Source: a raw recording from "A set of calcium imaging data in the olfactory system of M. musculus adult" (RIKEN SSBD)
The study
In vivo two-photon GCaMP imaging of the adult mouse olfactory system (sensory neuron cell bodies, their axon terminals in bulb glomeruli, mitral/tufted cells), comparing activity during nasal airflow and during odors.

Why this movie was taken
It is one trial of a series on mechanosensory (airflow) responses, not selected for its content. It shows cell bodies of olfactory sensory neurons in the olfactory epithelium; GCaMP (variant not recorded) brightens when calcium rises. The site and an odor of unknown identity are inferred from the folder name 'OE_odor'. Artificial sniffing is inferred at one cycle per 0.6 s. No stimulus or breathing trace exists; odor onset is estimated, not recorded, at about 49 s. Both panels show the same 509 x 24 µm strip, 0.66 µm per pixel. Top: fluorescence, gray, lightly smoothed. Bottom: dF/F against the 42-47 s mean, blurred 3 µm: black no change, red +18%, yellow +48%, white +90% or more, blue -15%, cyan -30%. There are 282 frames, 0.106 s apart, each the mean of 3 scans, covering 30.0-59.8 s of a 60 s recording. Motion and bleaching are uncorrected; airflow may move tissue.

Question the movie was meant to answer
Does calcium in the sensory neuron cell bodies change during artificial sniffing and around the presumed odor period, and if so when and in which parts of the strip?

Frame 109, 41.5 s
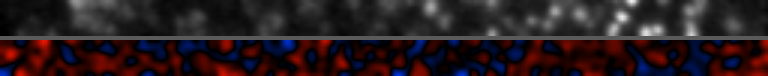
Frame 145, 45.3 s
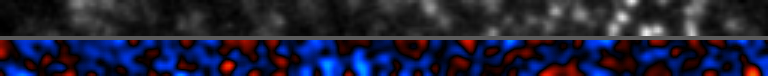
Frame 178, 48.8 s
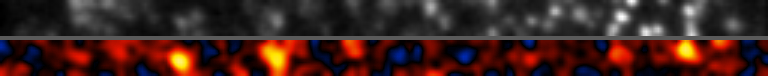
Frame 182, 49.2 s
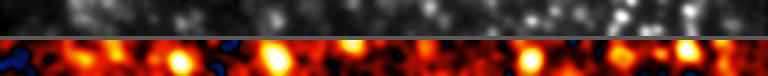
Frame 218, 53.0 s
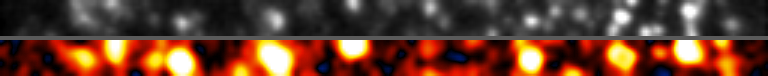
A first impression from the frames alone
Early and late responders are interleaved along the epithelium, so response latency does not sweep along the strip. At 48.7 s calcium is already up in two dim-half somata and, nearly 300 µm away, in the upper cell of the bright column. The edge cell and the late-starting soma lie between them and are still near baseline. A front of odor or pressure moving along the strip should recruit the cells in positional order. The interleaving points instead to a property of each cell, such as receptor affinity, cilia exposure or cAMP gain (inference). It weakens odor arrival along the strip as the cause of the stagger that the notes leave open, though very local differences in mucus are still possible. The notes say the order repeats in other trials.

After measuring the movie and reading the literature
Smell cells' start times show no sweep
In one strip of mouse smell tissue, 14 cells began responding to a presumed odor over about 0.4 seconds in a mixed-up spatial order that was largely repeated in four recordings, although cells at one end took longer to reach half strength.

Tests missing: no odor-free trial, second field, concentration series or raw scans were available. One result goes against the reader's wider wording: time to half-rise does follow position.

Olfactory sensory neurons mostly express one receptor type each and lie intermingled (established knowledge). The reader saw the first cells to brighten lying far apart with later cells between, and inferred that latency belongs to the cell.

The observation holds. At frames 175-177 two dim-half cells and the upper cell of the bright column are up, before the edge cell and the late soma between them. Both late cells start after both flanking early cells in 4 of 4 trials with each of six onset measures. Exact ranks are looser: the same three cells come first in 3 of 4 trials by exponential fit, and in as few as 1 of 4 by the 20% crossing. Across 14 cells, onset ran from 48.33 to 48.76 s without relation to position (rho -0.01; short ramp fits 0.18 and 0.00; 10% crossing -0.14). Equalising noise across cells left this unchanged. Neighbours 18-27 µm apart differ by 0.06 to 0.26 s after motion correction.

The inference is partly supported. Position dependence grows through the rise: 15% -0.35 and 20% -0.46, neither significant, then 25% -0.62 and 50% -0.87, the last in 4 of 4 trials. Within either half of seven cells the half-rise relation is not significant, so it may be two groups rather than a gradient. Depth, indicator level, local odor access or chance could cause it. Fitted onset also correlated with signal-to-noise (-0.63 before motion correction), so a remaining size bias is possible. Fast fronts are untested: a 0.2 s crossing would be detected only a third of the time, and air crosses the strip within a frame (established knowledge).

Could processing have made it? Each frame averages three scans, which blurs onset by up to 0.1 s but equally for all cells, so it cannot create 0.2-0.4 s differences. Spatial smoothing makes neighbours more alike, against the finding. I used the gray panel, not the blurred dF/F; whether its light smoothing includes time is not stated. Gray display clips two bright cells at plateau, shortening their half-rise; dropping them and the noisy cell leaves onset at 0.16 and half-rise at -0.84. The excerpt starts at 30 s and holds a full baseline. Frames are not duplicated and shifts stay at or below 0.4 px.

Seen: a repeatable, spatially mixed early/late split in 14 cells of one field. Inferred: a cell-level or very local cause. Untested: which one. Zak 2022 already reports latency varying from cell to cell in living epithelium; only the position test and the onset/half-rise contrast are left as new.

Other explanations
1. Slow front along the strip sets onset: about 5% as sole cause. Simulated monotone fronts crossing in 0.5 s were detected 100% of the time, 0.3 s 70%, 0.2 s 32%, 0.1 s 12%, so a fast front is not excluded. Ordinary air would cross 0.5 mm within one 106 ms frame (established knowledge) and is untested.

2. Detection bias from response size or noise: about 10%. It affects thresholds (rho -0.89 with SNR; noise moved early cells from about 48.5 to 48.6-48.8 s). Fitted onset still correlates with SNR (rho -0.63 before motion correction), which counts for this rival. Against: equal-noise refits kept the order, and F353 has dF/F 3.05 but starts late.

3. Fit-shape bias: slow cells can be given onsets too early by an exponential, hiding a sweep. Tested with short ramps (rho 0.18, 0.00) and 10% crossing (-0.14), which agree; 15-20% crossings lean towards position without significance. About 10%.

4. Sniff-locked motion: present (1-7% before odor), changes pair delays (N727-L690 in trial 29 falls from 0.15 to 0.06 s) but not the early/late split. About 5%.

5. Regional delivery, imaging depth, indicator level or chance clustering added to cell properties: can explain the half-rise difference; not distinguishable.

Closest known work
Nearest, opened: PMC9354957 (Zak 2022), two-photon imaging of OSN somata in the living mouse epithelium. It states that 'the waveform and response latency varied from cell to cell suggesting that multiple OSN subtypes are present in the imaging field'. Same: latency diversity among cells of one field and the same reading. Left as new: an explicit onset-position test, repeat of the early/late split over 4 trials, and the contrast with half-rise time. I did not find these in the passages read.

PMC7335155 (Zak 2020, opened, passages): OSN somata and glomeruli, tuning and antagonism; no latency-position analysis in passages read.

PMC6597857 (opened, passages): artificial inhalation; onset and rise vary among bulb cells; OSN input imaged at axon terminals.

PMC6826284 (opened): EOG test of chromatographic theory; no match for latency, onset or rise time.

Not openable: PMC18856 (Ma and Shepherd 2000, functional mosaic) and PMC8260259.

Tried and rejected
Threshold latency in SD units: tracks SNR. Sniff phase as a test of airflow travel: M720, N727, K660 peak near 0.2-0.3 s and most others near 0.57-0.02 s during odor, but N727 has the same phase before odor, so motion cannot be separated. Surround subtraction and ROI size: onset rho 0.11-0.21, half-rise -0.85 to -0.90, conclusions unchanged. Half-rise explained by baseline brightness or clipping: not supported. A smooth half-rise gradient: not established, since within-half tests fail.

